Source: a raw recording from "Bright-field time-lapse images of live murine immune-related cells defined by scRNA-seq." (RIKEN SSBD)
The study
The depositors filmed single live mouse cells without labels, then isolated each with an automated cell picker and assigned its type by single-cell RNA sequencing. One set covers three cell lines (T cell, leukemia, hematopoietic progenitor), the other primary blood CD4+ T, CD8+ T and B cells.

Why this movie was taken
It is one of many recordings in a collection pairing live-cell appearance with sequencing-defined type; it was not chosen for any event and may be uneventful. It shows one cell assigned to the T cell line, apparently imaged in a mixture of the three lines (inferred from the file name). No treatment or control is recorded; medium, temperature and substrate are unknown. Greyscale bright field, Nikon Ti2-E, 20x, one focal plane; brightness is optical contrast and depends on focus, not a reporter. 30 frames, 1 min apart, 0 to 29 min. The field is 32 x 32 µm, enlarged 4x by bicubic interpolation (0.08 µm per pixel shown, 0.32 µm originally), with fixed contrast. The crop appears re-centred on the cell in each frame, so travel cannot be read.

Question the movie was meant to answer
What do the outline, surface and internal texture of this cell look like over 29 minutes, and do they change?

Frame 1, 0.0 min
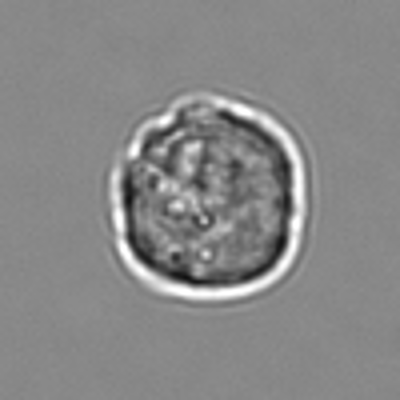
The subject is a single cultured T-line cell: a large nucleus wrapped in a fairly thin cytoplasm, with mitochondria, vesicles and lipid droplets packed into the remaining space. Beneath its membrane lies an actin-myosin cortex whose tension rounds the cell. In other lymphocytes, locally weakened cortex or membrane attachment lets pressure push out blebs, whereas actin polymerisation drives ruffles and lamellipodia; polarised cells tend to gather their centrosome and many organelles on one side of the nucleus. The recording asks how stable this outline and interior are over half an hour without any recorded stimulus.

At the start the cell is intact and mostly rounded, about 15 µm across, large for a resting mouse T cell but plausible for a growing line. Its cortex holds a smooth contour around most of the perimeter, but one sector carries a low, broad bulge and an adjoining lobe set off by shallow notches, so the surface is locally active or folded; one frame cannot distinguish bleb from ruffle. Refractile granules, probably vesicles or lipid droplets, concentrate toward that same side and the cell centre, while the opposite side is more uniform and probably holds much of the nucleus. That asymmetry hints at polarity, but a single focal plane cannot establish it.

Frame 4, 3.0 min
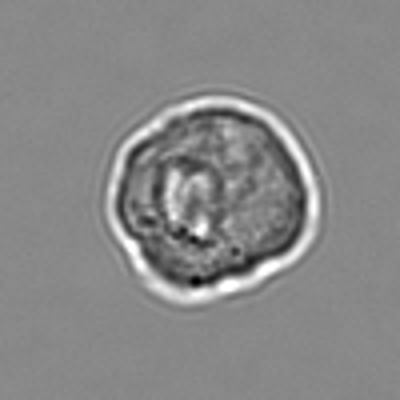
The cell is remodelling its cortex minute by minute. The bulge and notches seen at the start are smoothed out by 1 min, a blunt shoulder stands out on the organelle-rich side at 2 min, and by 3 min a broad lobe bounded by two shallow indentations has formed at a different part of the perimeter. Such turnover suggests actomyosin contracting in some sectors while others yield or are pushed out by actin. The lobe's granular content shows that cytoplasm fills it, but one-minute sampling cannot separate a bleb from a broad protrusion. Partial turning probably contributes between 2 and 3 min, because the texture and granules of the lower half swing round by about 20°, although flow inside a stationary outline could do the same.

Inside, organelles stay crowded on one side and the other remains finely textured, which strengthens the case for polarity. A rounded, dark-rimmed domain emerges on the organelle-rich side at 2 min and sharpens by 3 min, perhaps a vacuole, an organelle cluster or a surface fold seen face-on. Because granules switch from bright to dark, a focus shift may have revealed it rather than new assembly.

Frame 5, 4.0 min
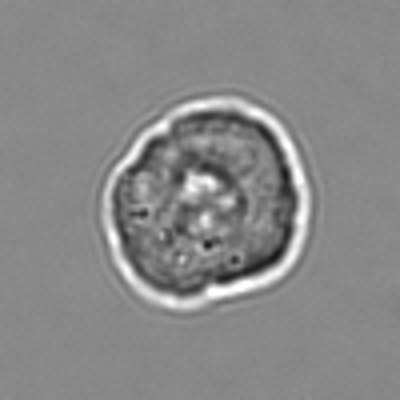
The cortex keeps shifting where it pulls in and where it yields, without a net change in cell size. Over this minute the indentation on one side of the granular lobe relaxes, so the lobe merges with the neighbouring organelle-rich margin into one broad curve, while its other boundary persists as a sharp notch. A new stepped concavity forms further round the organelle-rich side. Local actomyosin contraction flanked by softer cortex would probably produce this, and a lobe that broadens instead of rounding up and retracting looks less like a classic bleb. Folding or rolling remains possible.

The dark-rimmed domain persists for a third frame but now lies nearer the cell centre, its two elongated bright bands replaced by separate patches. Such rapid remodelling weakens the simple vacuole idea and favours a surface fold or a shifting organelle cluster. The row of dark granules beside it has broken up, through movement or focus, though granules still largely avoid the finely textured side, so the asymmetry holds.

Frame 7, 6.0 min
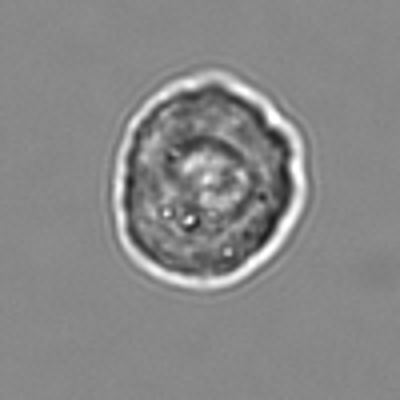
The cell turns partway round while its zones of cortical contraction keep shifting. Between 4 and 5 min the outlying granules, the central domain and the interior texture swing together by about 20°, and the sharp notch beside the granular lobe moves the same way. Turning alone is not enough, because the step on the organelle-rich side also smooths while the lobe is squeezed into a blunt wedge between two indentations, probably by local actomyosin contraction. By 6 min that wedge has relaxed into an even curve, and new notches and a low peak appear on the previously smooth, finely textured side. No single fixed leading edge is evident. The cell is now slightly elongated, without obvious shrinkage.

The dark-rimmed domain persists centrally, about 6-7 µm across, with a mottled interior and granules around its margin. Turning together with the granules weakens the surface-fold reading; it may be the nucleus, with patchy chromatin or nucleoli, or a central organelle cluster, so the earlier placement of the nucleus on the finely textured side is doubtful. Granules now also lie toward that side, weakening the case for polarity. Their dark-to-bright switch probably reflects vertical movement or focus.

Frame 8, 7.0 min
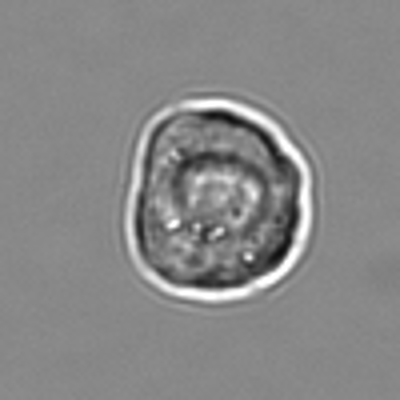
The cell draws in its longer axis and rounds up, as expected if the actomyosin cortex is evening out its tension. The low peak seen at 6 min flattens into a smooth arc and the neighbouring notches become shallower, though a slight corner remains there. The opposite flank has straightened, with a faint inward dip. The outline is about 1 µm shorter, probably through redistribution of cytoplasm into height rather than volume loss, although a small tilt could do the same.

The central domain now has a more continuous dark rim, with a mottled interior ringed by bright patches. Most refractile granules line its margin, and only a small dark spot overlies its interior. That exclusion favours the nucleus, with organelles packed around it, but no marker confirms this. Several granules keep their approximate places around the domain, so large-scale rolling is unlikely to explain this minute's reshaping. Their changed brightness and the sharper rim may partly reflect focus.

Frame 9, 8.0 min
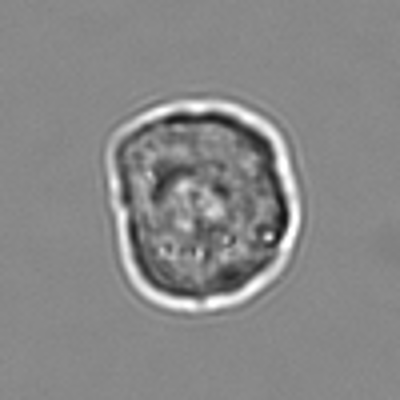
The cell turns partway round and spreads its outline again, so the rounding at 7 min was a brief swing in cortical tension. Five granules, from the row below the central domain to one near the opposite flank, shift the same way round the cell by about 20-35° each. That is best explained by turning of much of the cell body, while the unequal amounts show deformation or cytoplasmic flow as well. The turn is in the same sense as the one at 5 min.

The corner and the faint flank dip of 7 min appear to have been carried round with the granules, and now stand as a sharper shoulder above a sharper notch. The cortex therefore probably tightened at the notch rather than raising a wholly new bulge. A small pinch appears at the cell's lower edge. The footprint widens by about half a micrometre along both axes, probably as cytoplasm is redistributed from height to width, though tilt could contribute.

The central domain loses its continuous dark rim, keeping one arc and a short segment around mottled contents. A tilted or refocused nucleus remains plausible, but the organelle-cluster alternative stays open; one frame does not show nuclear envelope breakdown.

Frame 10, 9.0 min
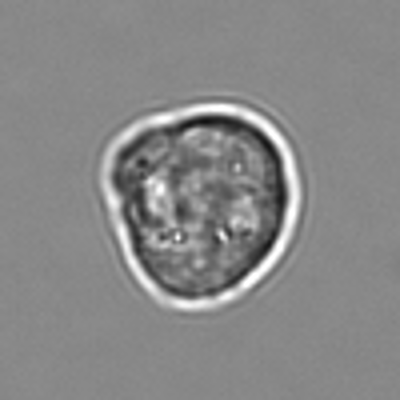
The cell concentrates its deformation in one sector. The blunt shoulder of 8 min becomes a distinct lobe, set off by the earlier flank notch and a new shallow indentation across its upper edge. Elsewhere the outline smooths: the lower pinch disappears and the opposite flank becomes an even curve tapering toward the lower end. Overall size hardly changes, so the cell is probably redistributing cytoplasm as the cortex tightens at the lobe's base and yields between the notches. A dark granule lies inside the lobe, where fainter spots were already present. It therefore contains organelle-bearing cytoplasm, unlike a newly formed, organelle-free bleb, though a fold or slow bulge remains possible.

Inside, the central domain loses its remaining dark arc, and an elongated bright patch appears near the lobe's base. Bright granules still lie below the centre, but the one near the opposite flank cannot be matched confidently. Organelle movement, turning or refocusing could all contribute, leaving the nuclear identification less secure.

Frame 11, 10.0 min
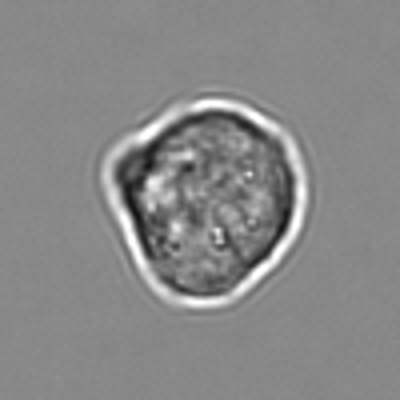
The cell tightens its cortex around the base of the lobe, reducing it from a broad bulge to a small corner about 2-3 µm across. The lobe's tip barely moves relative to the rest of the cell, while the margin above it draws inward and the flank notch below straightens, so the lobe has probably narrowed by contraction at its shoulders rather than growing outward. A dark band now separates it from the granular body and its contents look nearly uniform, with the dark granule gone. This revives the bleb reading that I discounted at 9 min, although organelles squeezed back into the body, a ruffle or a thinner fold would look similar.

Two faint dents form on the far side, and a fine dark line runs inward from the lower one toward a bright granule pair, perhaps a surface crease. That pair and another granule nearly keep their places, arguing against large-scale rolling. The central domain still has no clear rim.

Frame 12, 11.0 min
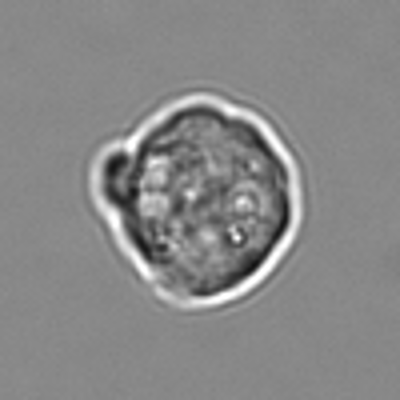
The cell now pushes the small corner out into a rounded knob with a defined neck, which looks more like a pressure-driven bleb than anything earlier. The knob is about 4 µm across, with a sharp notch above and a shallower one below. It stands roughly half a micrometre farther from the opposite margin than the corner did. The cell body's dark margin continues across its base, as expected if membrane has bulged off a contracting cortex that remains behind. The knob lacks the crowded granules of the body but holds one faint bright patch, so it may not be organelle-free, and a constricted fold remains possible.

The cortex shifts elsewhere too: both far-side dents and the dark crease vanish, so that crease was transient, while a new notch forms near the top. The bright granule pair, if matched correctly, moves about 1.5 µm away from the knob. A ringed bright spot beside it may be a refocused granule or vesicle. Cytoplasmic flow or partial turning could contribute, and the central domain remains unresolved.

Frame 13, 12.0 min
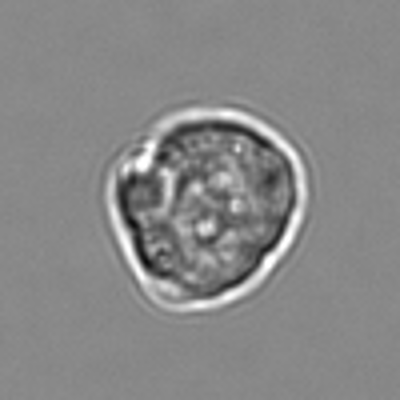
The cell pulls the knob back toward its body, as expected if actin and myosin rebuild a cortex beneath a bleb. Its lower notch disappears and the knob merges into a straighter flank, while the upper notch survives beside very bright, irregular patches, possibly crumpled membrane from the collapsing bulge. A more uniform pocket about 3 µm across remains inside the margin, bounded inward by a curved bright band that may be the old neck or a fold seen edge-on. Retraction within a minute or so supports the bleb reading, but a fold turning over the cell could look the same.

The outline shortens by about 0.9 µm along both axes, partly because the knob is lost; cytoplasm may also move into height. The top notch smooths, a shallow dent forms on the lower far flank, and a pale, granule-poor cap becomes clearer at the lower end, perhaps another small bleb or thin edge. The bright granule pair may have moved about 2 µm back toward the knob, hinting at reversing flow or turning, but matching is uncertain. The nucleus remains unresolved.

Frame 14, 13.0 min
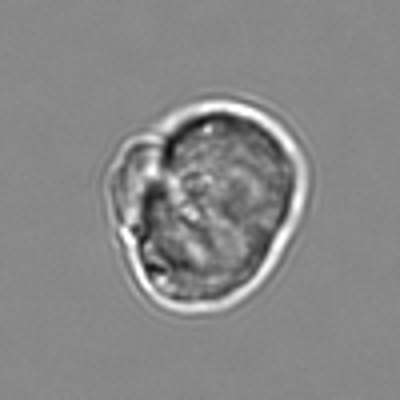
The cell now raises a broad, pale bulge on the flank where the knob had sunk back. The bulge is about 8 µm long and 3 µm deep, with a thin edge and few granules, while the body's dark margin continues behind it as a stepped inner boundary. This fits membrane lifting off a contracting cortex, allowing fluid cytoplasm to fill the gap. Its outer edge has barely advanced except near the old upper notch, so much of the bulge probably appeared as the granular body drew inward. A thin ruffle or fold seen side-on remains possible. Retraction at 12 min was therefore incomplete or quickly reversed.

At the lower end, granular cytoplasm now fills most of the pale cap, as expected if a small bleb was reabsorbed. The far-flank dent is nearly straight, and the cell is about 0.7 µm longer. A bright streak runs inward from the bulge's base, perhaps a crease or aligned organelles. The bright granules have largely dimmed, and the few possible matches do not shift consistently, so turning and refocusing cannot be separated. The nucleus remains unresolved.

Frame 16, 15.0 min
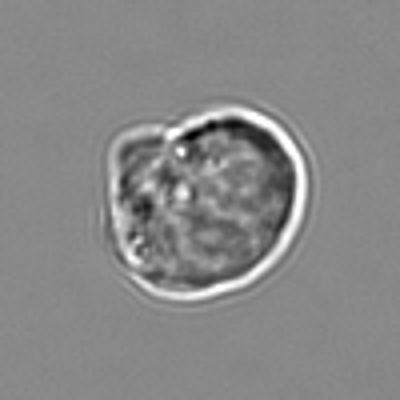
The cell turns partway round and refills the pale bulge with granular cytoplasm. At 14 min the bulge has thinned to a crescent, and by 15 min its stepped inner boundary is gone. In its place stands a broad, blunt shoulder containing mottled, granule-bearing cytoplasm, sharply notched only at its upper end. This fits a bleb whose old cortex breaks down or is overtaken as a new one forms beneath the membrane, letting organelles flow in, although a fold unrolling could look similar.

Between 13 and 14 min the interior texture swings by about 24°, opposite in sense to the turns at 5 and 8 min, and a granule pair on the lower flank and another near the top shift the same way. The pair and a central granule then nearly stay put, so the turn was brief. The notch moves much less than the interior, so rigid rolling alone is insufficient. The cell's long axis tilts by about 30° over the two minutes but shortens by only about half a micrometre, so little cytoplasm need have moved into height. Granules remain concentrated near the shoulder, opposite a smoother dark margin, restoring some asymmetry; the nucleus remains unresolved.

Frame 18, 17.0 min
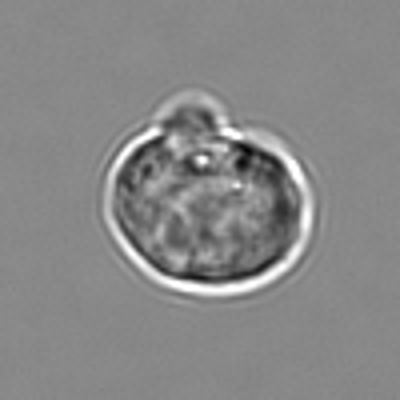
The cell pinches its shoulder off into a prominent knob, which shifts along the cell edge. At 16 min a dark, probably cortical, band separates the shoulder, now a pale, granule-poor lobe, from the body. By 17 min that band is gone, and the knob, about 6 µm wide and 3 µm high, stands between two neck notches with mottled cytoplasm inside and a pale cap. Cytoplasm has probably entered through a gap in the contractile cortex, pushing unsupported membrane ahead. A second, shallow pale bulge beside it at both times points to more local detachment.

The lobe's two boundaries swing about 30° the same way from 16 to 17 min. Three central granules may follow, but the brightest could equally have stayed in place, and the mottled far half shows no clear matching swing. The lobe and its neck therefore probably moved along the cell edge, or the near side sheared round, more than the whole cell turned. A change of viewing angle could exaggerate the knob.

The rest of the outline is smooth. Granules cluster beneath the knob, opposite a broad mottled region that may be nucleus, strengthening the polarity reading; a uropod-like rear is possible, but migration cannot be read here.

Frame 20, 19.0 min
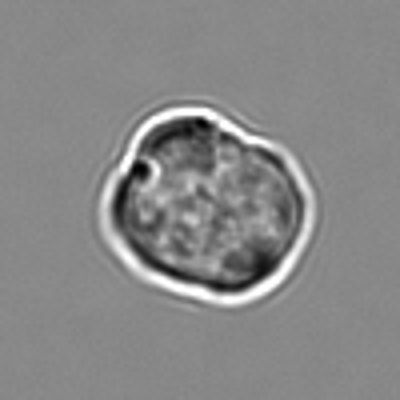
The cell stops constricting the knob and takes it back into a broad, body-filled dome. By 18 min the knob has sunk and its far-side neck notch has straightened out. By 19 min the boundaries of the protruding sector have spread apart in opposite directions, from about 5 to 10 µm, if the new shallow notch marks one of them. Relaxation of the contractile ring probably lets cytoplasm flow in and rejoin the body. The dome's dark, granular edge in place of the pale cap fits a refilled bleb with a rebuilt cortex. Opposite movement of the boundaries argues against simple turning. The neighbouring pale bulge also disappears, while a corner that rises on the adjacent flank at 18 min is smooth a minute later.

A dark, round body about 1.5 µm across, with a bright crescent, now sits at the remaining sharp notch. It lies close to a ringed granule seen there at 18 min, so it may be that granule refocused, though a deep membrane infolding would look similar. The other bright granules are lost and a dark patch appears on the opposite side, weakening the uropod-like polarity reading.

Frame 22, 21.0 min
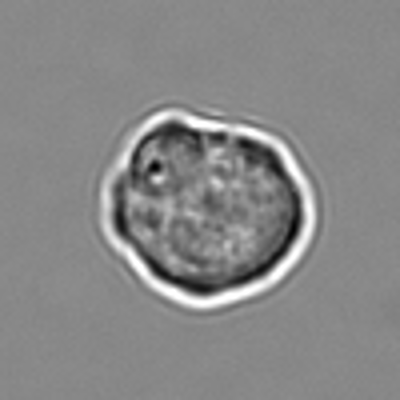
The cell flattens its refilled dome, then pushes the same sector out again. By 20 min the dome has levelled and the upper notch has smoothed, while a central dark streak and bright patch nearly keep their places. This supports local cortical contraction over turning. By 21 min a blunt corner rises beside a newly straightened or slightly indented flank, with little net change in cell size, as expected if tension is redistributed rather than volume lost.

The dark round body moves from the notch to nearly 2 µm inside the margin and looks smaller. This makes a granule or vesicle likelier than the infolding considered at 19 min. A partly dark-rimmed domain, about 5 µm across, now surrounds it, perhaps a lobe seen face-on or a cytoplasmic pocket.

The dark patch on the opposite side persists at 20 min, then gives way to a finely textured interior bordered below by faint curved bands. The nucleus may lie there, but tilt or refocusing could produce this sudden change.

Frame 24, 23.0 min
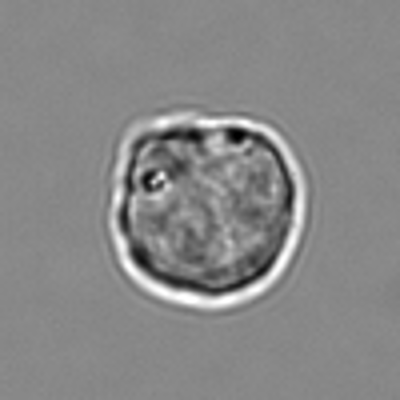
The cell evens out its cortical tension and rounds up. The corner raised at 21 min sinks by 22 min and the indented flank beside it fills out, while the outline narrows by about 1.4 µm with almost no change in length. Cytoplasm has probably moved into height. The relaxation is incomplete: at 22 min the dark margin breaks at both ends of the formerly protruding sector, and by 23 min one break has nearly closed while the other holds a bright patch between dark spots. These may be remnants of the lobe's neck or small membrane folds. A blunt corner with a thin, pale edge then returns in this sector, so its cortex still seems softer or more active than the rest.

The round body stays close to the same flank, becoming bright-centred, then dark-ringed. Its persistence further favours a vesicle or lipid droplet moving through focus. The dark-rimmed domain around it shrinks to a short arc, more like a transient lobe or fold than a stable compartment. The nucleus remains unresolved.

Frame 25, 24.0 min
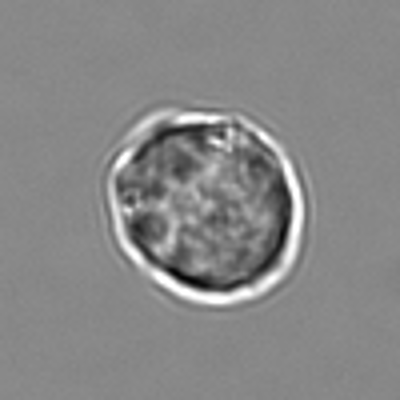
The cell appears to turn partway round while redistributing its cortical contraction. The blunt corner moves toward the flank holding the round body, and the body, the bright-and-dark cluster near the top and the end of the thin pale edge all shift the same way, by very roughly 10-25° if matched correctly. The unequal shifts mean the cell deforms as well as turns, though cytoplasmic flow could carry the granules.

The old corner's shoulder flattens, with a pale rim outside its dark margin, probably residual bleb membrane or a thin fold. The flank below, slightly indented before, now bows outward, and its dark margin fades where mottled cytoplasm meets the edge, as expected if locally soft cortex yields. A small notch forms beside the top cluster. Overall size barely changes.

The round body probably lies closer to the membrane and looks smaller, which fits a vesicle or droplet shifting in position or focus. A new dark domain beside it, about 3 µm across, may be a fold or cytoplasmic pocket; the nucleus remains unresolved.

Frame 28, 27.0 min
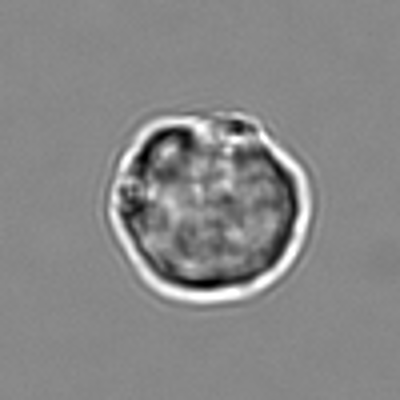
The cell finishes another round of bulging and recovery in its active sector. The pale rim swells into a low, granule-poor dome by 25 min, sinks by 26 min, and by 27 min gives way to a broad curve backed by a thick dark margin that hooks inward at its upper end. This fits a bleb regaining a contractile cortex, with the hook as a remnant of its neck, though a folded ruffle could look similar.

The round body and the top cluster still flank this sector without shifting consistently around the cell, so local contraction explains the change better than continued turning. The top cluster moves about 1 µm outward by 26 min into a small peripheral cap with a broken margin, perhaps granules entering a bulge or membrane crumpling there.

The dark domain beside the round body persists through 26 min, joined by a second, similar one from 25 min; both fade by 27 min. Their steady positions suggest internal pockets more than surface folds, but focus may explain the fading. The nucleus remains unresolved.

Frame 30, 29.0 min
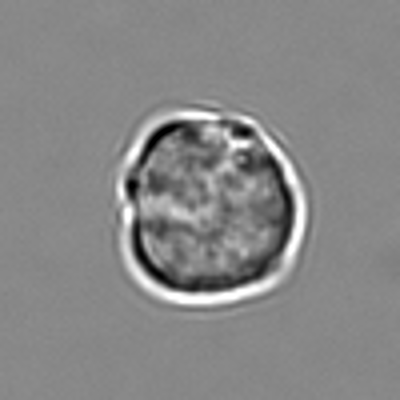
The cell shifts its cortical bulging from the recovered sector to the cap beside it. By 28 min the cap swells into a broad dome that carries its dark granule outward, then sinks by 29 min to a low corner. A neighbouring patch of weak cortex probably yielded and was then retightened, although a fold could look similar. Meanwhile the granular swelling around the round body draws in, leaving a dark spot at a small notch, and the recovered sector becomes a smooth curve with a dark margin. The outline narrows by about 1 µm and lengthens by roughly half as much, so contents are probably redistributed rather than lost.

A small bright-centred, dark-ringed body appears beneath the cap, probably a vesicle or droplet coming into focus. Over 29 min the cell stays intact and near its starting size while its surface repeatedly remodels. It shows no division or lasting collapse; nuclear position and stable polarity remain unresolved.

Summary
A growing T-line cell keeps its shape by balancing internal pressure against a contractile actin-myosin cortex. Where that cortex weakens or loses its membrane, cytoplasm can push the surface out until a new cortex pulls it back. This cell probably repeated that cycle throughout. From 0 to 8 min it formed shallow lobes and notches at shifting sites, partly carried round as the cell turned, with brief rounding at 7 min. From 9 min deformation was mostly concentrated in one sector: a lobe formed, became a necked knob at 11 min and sank by 12 min. A broad pale bulge at 13 min filled with granular cytoplasm by 15 min. A larger knob at 17 min widened into a dome by 19 min, and a corner rose at 21 min and sank by 22 min. A pale rim swelled at 25 min and recovered by 27 min, before a neighbouring cap rose and fell at 28-29 min. Much of the cell body turned by about 20-30° at 4-5 and 7-8 min, probably also at 2-3 min, and the opposite way at 13-14 min. The lobe's 30° swing at 16-17 min and the shifts at 23-24 min are less clearly turning. The cell stayed intact, about 15 µm across with an outline area ending about 6% smaller, and did not divide.

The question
The movie answers this partly. The outline answer is clear: the cell is mostly rounded, with local lobes, notches and pale bulges that change within a minute or two, without lasting spreading or collapse. Frames at 11, 13, 17, 19, 25 and 28 min show this best; 0 and 29 min show similar overall size. The interior is granular, with bright or dark bodies and finer-textured regions, and its pattern also changes (0, 8, 12, 21 and 29 min). However, turning and focus could cause much of that change. One plane per minute without markers cannot confirm blebs, locate the nucleus or establish polarity. One cell cannot define a T-line appearance: of three other T-line cells in the collection, one stays smooth and nearly circular throughout, one is repeatedly elongated with a drawn-out tail, and one changes shape more than this cell.

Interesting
1. The cell returned to roughly one sector for most bulges after 9 min. A persistently weak cortex or a uropod-like rear could explain this; recurrence is moderately certain, the cause is not, and turning makes it harder to know whether the same patch of cortex was involved. Films every few seconds with F-actin, myosin and membrane markers, with and without blebbistatin, would test it.

2. Pale, granule-poor bulges repeatedly filled or sank within about 1-2 min. This may reflect cortex rebuilding beneath detached membrane, and the pace matches the 1-2 min described for bleb retraction in other cells [PMC4632591]. I am fairly confident of the sequence, less so that these were blebs rather than folds. Fast volumetric imaging of actin, ezrin and membrane would separate them; a viability dye would help exclude early death.

3. A dark-rimmed central domain appeared from 2 to 8 min, turned with the granules at 4-5 min, then lost its rim, while a separate round body stayed near the active flank from about 19 min. The domain could be a nucleus turning or leaving focus, the body a droplet or vesicle. Confidence is low; DNA, lipid and lysosome dyes with z-stacks would identify them.

